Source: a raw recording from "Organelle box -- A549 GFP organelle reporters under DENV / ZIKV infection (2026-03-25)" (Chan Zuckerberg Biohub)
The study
Live A549 human lung adenocarcinoma cells, each well carrying one GFP-tagged marker (NPM1, H2BC21, ACTB, SLC3A2 or G3BP1), were imaged in 3D on a spinning-disk confocal in two uninfected wells, a Dengue-virus well and a Zika-virus well. With this marker there are 9 Dengue, 9 Zika and 17 uninfected fields.

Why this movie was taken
It is one field of the Dengue-infected well C4, part of a collection for comparing organelle markers and cell shape over time with and without virus. It was not chosen for what it shows. Left: GFP-tagged SLC3A2, a plasma-membrane marker, as a maximum projection that may not span the cells' whole depth (gamma 0.7, fixed contrast; the brightest parts can saturate). Right: label-free phase of the same field, one plane, reconstructed from brightfield. Scale 0.353 µm per pixel. Only four frames, at 0, 6, 12 and 18 h after the first; filming began a few hours after virus was added, and the dose is not given. No channel reports which cells are infected. Cells can move, divide or detach unseen between frames. Bleaching, drift and focus are uncorrected. Fields of one well may overlap and are not independent replicates.

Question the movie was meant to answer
Do the SLC3A2 signal, cell shape and cell number change over 18 h in a Dengue-infected well, and if so, does this differ from uninfected wells?

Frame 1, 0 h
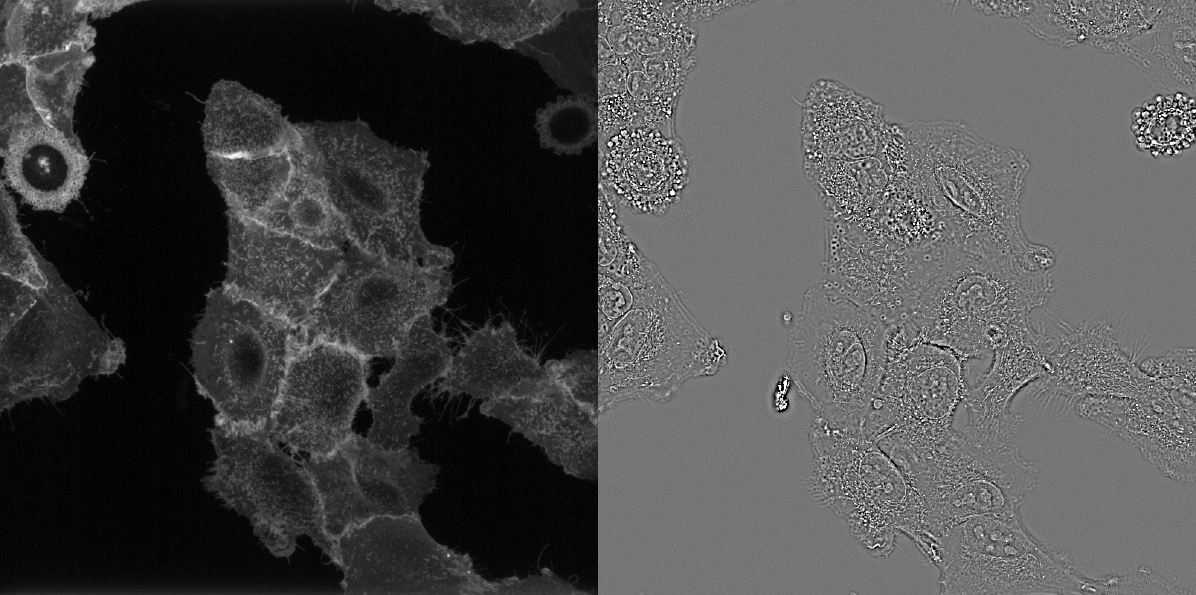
These A549 cells are lung epithelial cells that grow as flat islands, joined at their borders and crawling at free edges. SLC3A2 (CD98 heavy chain) is a single-pass surface glycoprotein that carries amino-acid transporters such as LAT1 to the plasma membrane and also binds β-integrins, so its GFP tag outlines the cell surface. From other work, Dengue virus enters by endocytosis and replicates on remodelled ER membranes, usually releasing progeny only after many hours. The experiment asks whether that burden alters surface SLC3A2, cell shape or cell number. Nothing here identifies infected cells.

A few hours after exposure, most cells look spread and intact, and they cover about half of the field. SLC3A2 is strongest where neighbours meet, probably because two membranes stand side by side there, and it marks short surface threads, likely microvilli, along with fine protrusions at free edges. The membrane signal dips over nuclei, while phase shows smooth nuclear outlines with nucleoli and granular cytoplasm. Cells already differ in brightness.

Two cells have rounded up, and SLC3A2 outlines the beads on their surfaces, so the beads are membrane blebs. One, bright, sits beside the left-hand cluster; the other, dim, abuts a thin cell on the opposite side. Dividing, re-spreading and detaching cells can all bleb, and uninfected wells hold similar cells, so virus need not be the cause. Their dark centres probably reflect limited projection depth.

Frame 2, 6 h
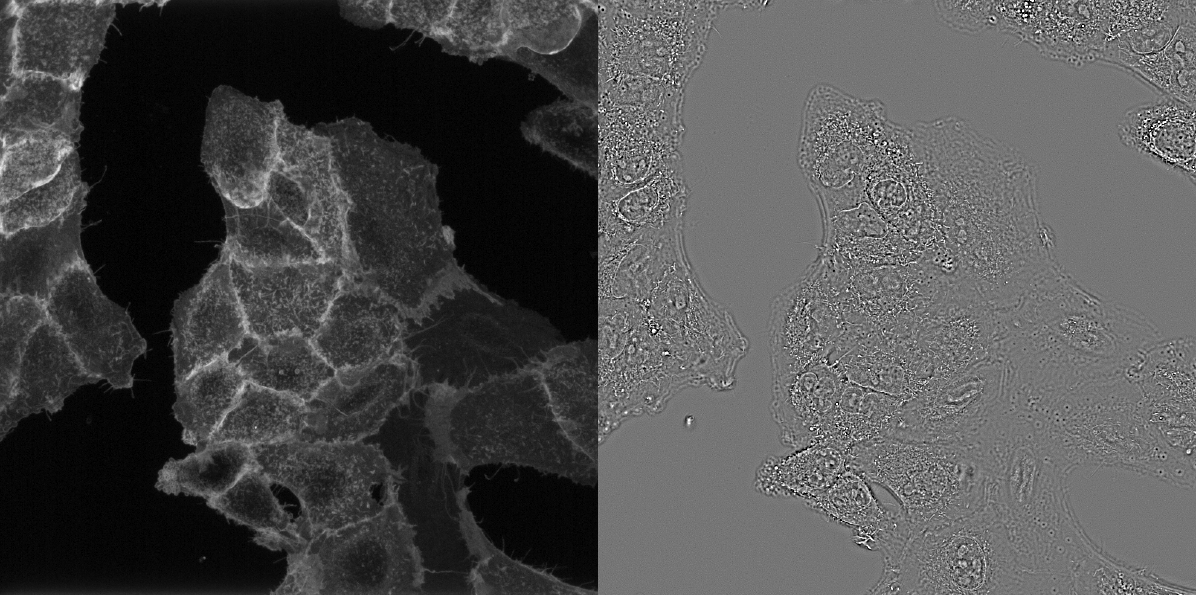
The epithelium is still growing and crawling, with no sign of collapse: cells now cover about 60% of the field, up from about half. Beside the left-hand cluster, two bright cells pressed along a shared border, each with its own nucleus, lie where the rounded cell was, which favours mitosis for that cell, although the division itself fell between frames. On the opposite side, a flatter, granular cell with one beaded end occupies the other round cell's place, so that cell, or a daughter, has probably begun to re-spread rather than detach.

The central island is now divided into more, smaller polygonal cells outlined by SLC3A2, consistent with division and closer packing. Toward the neighbouring group, which it touched at 0 h only through a narrow cell and fine protrusions, broad thin cells now fill the space and widen the contact. They are dimmer, perhaps because flat membrane with few folds or microvilli adds little signal, or because they express less tag. Two compact cells at the island's lower edge frame a gap, one ending in a beaded tip; they may be retracting or newly divided.

SLC3A2 remains at borders and on surface threads, so the cells keep a surface pool, although this does not measure how fast new protein arrives. Early infection could look like this, as could uninfected growth.

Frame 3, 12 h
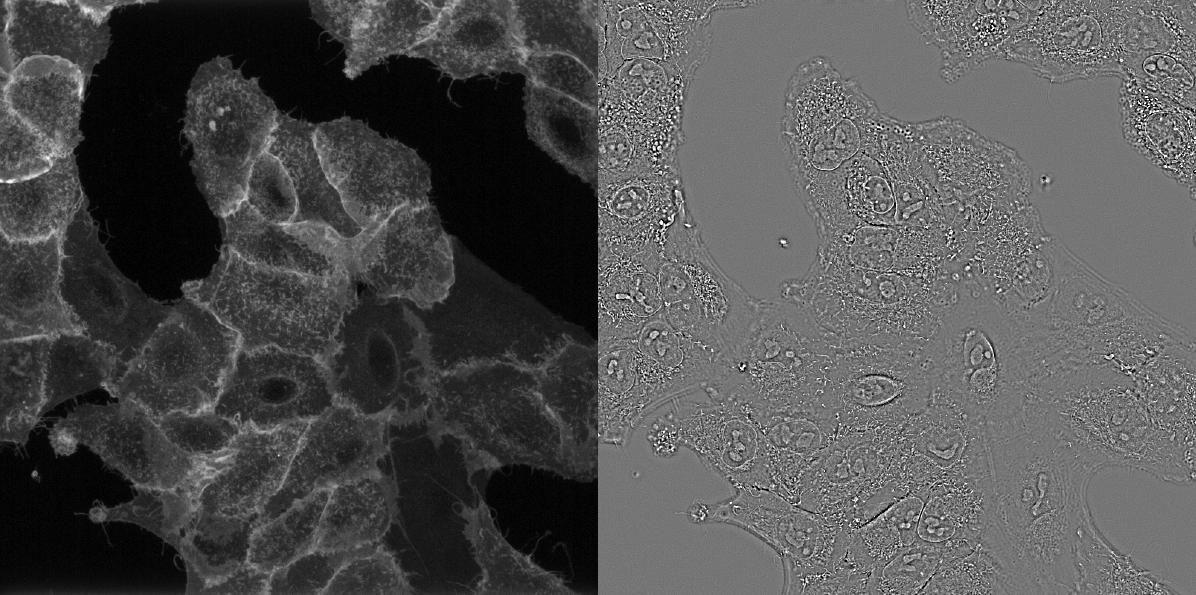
The epithelium is closing its gaps: the left-hand cluster and the central island now touch through thin, spread cells, the small holes at the island's lower edge are gone, and cells cover about 70% of the field. Crawling and spreading probably drive this, with division perhaps adding cells, as closely paired cells low in the island suggest. No cells there have visibly rounded up or left a gap, although the two compact cells cannot be followed individually. Two cells at this edge end in beaded or threaded knobs, likely retracting tips; the beaded one resembles the tip already present at 6 h.

On the island's far upper side, compact cells richer in surface threads occupy the place of a broad dim cell. It may have contracted or divided, or neighbours moved in; six hours hides which.

SLC3A2 still marks borders and microvilli-like threads, and folds up where cells overlap. Two flat cells show a sharp nuclear void, one with a faint rim. Uninfected cells show such rims too, so surface membrane sloping over the bulging nucleus is a sufficient explanation, though tag in surrounding ER is not excluded. One upper cell carries bright clumps, the larger two about 2 to 2.6 µm across. They could be clustered endosomes or membrane debris on the cell, and similar clumps occur without virus. No widespread rounding or loss appears, so any infection here is not yet visibly cytopathic.

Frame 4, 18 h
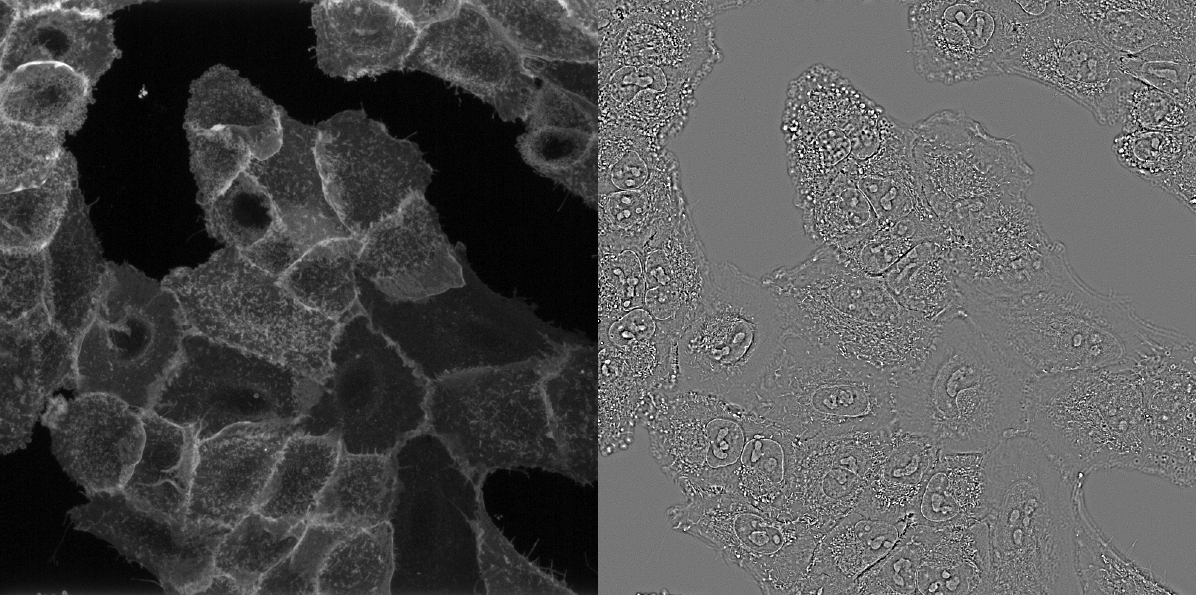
The epithelium stays alive and keeps rearranging, now covering about three-quarters of the field. Beside the left-hand junction and in mid-island, the cells are broader and poorer in SLC3A2-marked threads than those there at 12 h, with interior signal about a quarter to a third lower, while their thread-rich neighbour has brightened by roughly a quarter. In other cells, spreading draws membrane from folds and blebs (PMC3728925), so microvilli are probably absorbed here, though lower tag expression or internalisation could also dim them. The sharp nuclear voids of two flat cells have softened as others appeared elsewhere, so cell height or projection depth probably shapes them more than infection does.

The uppermost cell, a single outline at 12 h, has given way to two SLC3A2-bordered cells with two nuclei close together, which favours division, although a neighbour could have moved in. Coarse round beads in phase stud their margins, where SLC3A2 outlines them, so many are surface blebs rather than vacuoles or lipid droplets. A second close pair with beaded edges lies near the opposite side, where one cell lay at 12 h, probably also daughters. From other work, blebs accompany division and spreading as well as apoptosis (PMC3728925), and uninfected wells also contain beaded pairs.

The lower island's borders are straighter, but about as many nuclei lie there as before. The threaded knob is gone and a spread edge lies there, while the beaded one persists.

Through 18 h, no widespread rounding or loss appears, and nothing here requires virus as the cause.

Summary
A549 cells form an epithelial sheet by adhering to neighbours, crawling at free edges and dividing. SLC3A2 carries amino-acid transporters to the surface and binds integrins, so its GFP tag outlines borders and microvilli-like threads. At 0 h wide gaps surrounded the central island, which touched one neighbouring group only through a narrow cell, and two cells were rounded and blebbing. By 6 h a close pair occupied one rounded cell's place, suggesting mitosis, and a flatter cell occupied the other's. The central island held smaller polygons, while thin, dim cells widened its bridge to the neighbours. By 12 h it had joined the left-hand cluster, probably through spreading as well as division. By 18 h some cells near that junction and in mid-island were flat and dim beside thread-rich neighbours, and two more close pairs with blebbing edges, probably daughters, stood where single cells had been. Known Dengue replication occupies invaginated ER membranes (PMC8041242) and can burden secretion, but SLC3A2 stayed at cell borders throughout and no widespread rounding or loss appeared. Which cells were infected is unknown.

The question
This movie answers partly: it describes change in one Dengue-well field but cannot assign a cause. SLC3A2 keeps its border and thread pattern in all four frames. Its mean signal over cell-covered area changes by only about 2%, while individual cells brighten or dim by about a quarter to a third, most clearly between 12 and 18 h. Cells change shape by spreading, compacting and rounding. Covered area rises from about half to three-quarters of the field, roughly 1.6-fold, and visible nuclei rise from about 25 to about 40 by eye, although focus hides some and cells may have entered the field. In four uninfected fields measured identically, covered area rose about 1.6- to 2.1-fold and mean signal changed by about −2 to +16%. Those fields also show flat dim cells, nuclear voids and blebbing pairs. This field therefore shows no clear departure from uninfected growth. Its covered area rose at the low end of their range, but it began more crowded than most of them, and a second field of the same Dengue well, also crowded, rose about 1.4-fold. Whether a small difference exists is not answered; it needs all 17 control fields, matched for starting density, and more than one infected well.

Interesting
First, dim, smooth cells persist beside bright, thread-rich ones from 6 h, and more appear by 18 h. Spreading may consume microvilli, or these cells may express less tag. Uninfected fields hold the same contrast, so virus is not needed; its cause is uncertain. Full-depth stacks, surface CD98 staining and an independent membrane dye would separate these.

Second, at 18 h a flat cell beside the left-hand junction carries a curved SLC3A2 band reaching into its nuclear void. The band runs on from the cell border, and uninfected cells show similar arcs and rims, so a surface fold over the nucleus is likelier than tag held in ER or Golgi. Confidence in a viral link is very low. Optical sections with an ER marker, plus Dengue NS3 or double-stranded RNA staining, would tell.

Third, cells in three places look blebbed and paired in turn: the rounded cell at 0 h precedes a pair at 6 h, and two single cells at 12 h precede beaded pairs at 18 h. Division with blebbing while daughters spread would explain this; apoptotic blebbing is less likely while the nuclei look intact, but the six-hour gaps hide the events. Imaging every few minutes with a chromatin marker and a caspase reporter, then viral staining, would test it.

